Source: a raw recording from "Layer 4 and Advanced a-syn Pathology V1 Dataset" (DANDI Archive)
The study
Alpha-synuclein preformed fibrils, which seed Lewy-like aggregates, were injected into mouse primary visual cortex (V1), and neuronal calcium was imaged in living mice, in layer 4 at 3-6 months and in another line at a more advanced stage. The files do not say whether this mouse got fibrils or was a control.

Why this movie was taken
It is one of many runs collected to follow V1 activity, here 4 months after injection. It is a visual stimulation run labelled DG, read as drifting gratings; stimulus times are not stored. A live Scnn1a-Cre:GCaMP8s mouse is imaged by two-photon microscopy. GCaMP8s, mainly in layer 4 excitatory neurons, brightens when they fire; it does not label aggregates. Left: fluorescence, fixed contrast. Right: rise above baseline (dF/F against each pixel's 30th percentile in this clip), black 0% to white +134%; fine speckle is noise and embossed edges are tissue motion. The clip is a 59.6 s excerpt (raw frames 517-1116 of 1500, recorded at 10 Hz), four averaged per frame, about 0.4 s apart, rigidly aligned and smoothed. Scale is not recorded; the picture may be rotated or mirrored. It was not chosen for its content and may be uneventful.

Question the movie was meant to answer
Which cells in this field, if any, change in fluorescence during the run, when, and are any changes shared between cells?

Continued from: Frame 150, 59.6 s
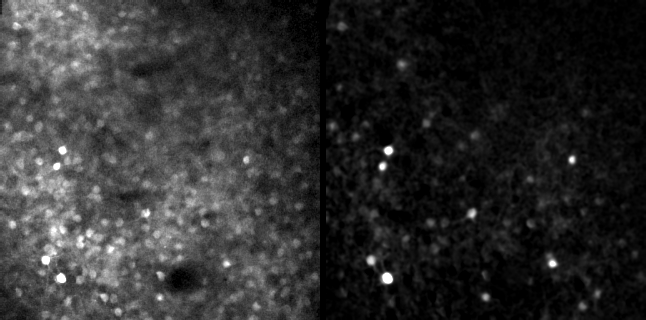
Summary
Layer 4 excitatory neurons relay thalamic visual input through local recurrent circuits. Their spikes let in calcium, which GCaMP8s reports as a brighter soma. Over this minute, firing stays sparse and keeps moving between cells until about 54 s, when many join at once. An edge neuron is far above baseline from the start, fades from about 17 s and is close to baseline by 22.8 s. Cluster neurons fire strongly at 6.4-10.4 s and 11.2-15.2 s; the first resumes weakly at 12.8 s, and the second restarts at 16 s, 28 s and 55.2 s. Smaller overlapping responses include a row of touching neurons from 17.2 s and an adjoining pair that fires at 24.4-28 s and again from 36.8 s. Larger bursts appear at 42 s in a previously quiet neuron, at 43.6 s and 45.2 s in cluster cells, and at 52.8 s in a lower cluster neuron that stays bright to the end. The 45.2 s cell fires again from 53.6 s. Diffuse signal rises and falls repeatedly. Its dips leave the pattern of quiet cells unchanged, pointing mainly to axonal and dendritic calcium, whereas the blur near 41.6-43.6 s and 54.4-56.4 s indicates tissue or focus movement. Most cells bright in raw fluorescence show little rise at any one moment.

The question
The movie answers it partly. It shows clearly that individual somata change and when: the cluster neuron at 15.6 s, the previously quiet neuron and lower cluster cell at 44.8 s, and several very bright somata at 59.6 s are good examples. Before about 54 s, groups such as that at 11-12 s hold no more simultaneous starts than randomly shifted timing can give. Around 54.8 s about a dozen of 56 measured somata start within 1.2 s, more than chance, though tissue movement then may inflate the weaker ones. A spontaneous run from the same mouse also holds an above-chance cluster of starts, so such events need not be driven by gratings. Field-wide changes in diffuse signal, such as the dip at 22.8 s, do not establish synchronized firing of somata. Without stimulus times or treatment, neither grating responses nor an alpha-synuclein effect can be identified.

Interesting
Some neurons stay bright far longer than one burst should last: the edge cell for about 19 s and the lower cluster cell for almost seven. Repeated spiking is likely; prolonged visual drive, altered inhibition or impaired calcium clearance could explain it. Raised activity and synchrony, with fewer inhibitory markers, are reported in layer 2/3 of fibril-injected mice (PMC8643497), but this mouse's treatment is unknown. I am confident of the duration, not the cause. Stimulus-aligned repeats, vehicle controls and targeted recordings would test this.

Touching or adjacent neurons often diverge. The pair near the elongated vessel fires twice, at about 25 s and 37 s, with the dominant member swapped, and firing spreads along three touching neurons at 17-20 s. This fits the mixed orientation preferences known in mouse V1 (PMC5078743), or different synaptic strengths. The divergence is fairly secure, though signal spill between touching cells matters. Tuning curves and neuropil-corrected traces would help.

Thin processes brighten with active somata at 43.2-44.0 s and, more faintly, at 59.6 s. They are probably dendrites carrying calcium from back-propagating spikes or local synaptic input; confidence is moderate for the first and low for the second. Faster, higher-magnification imaging could compare soma and dendrite onsets, and volumetric imaging could confirm the connection.

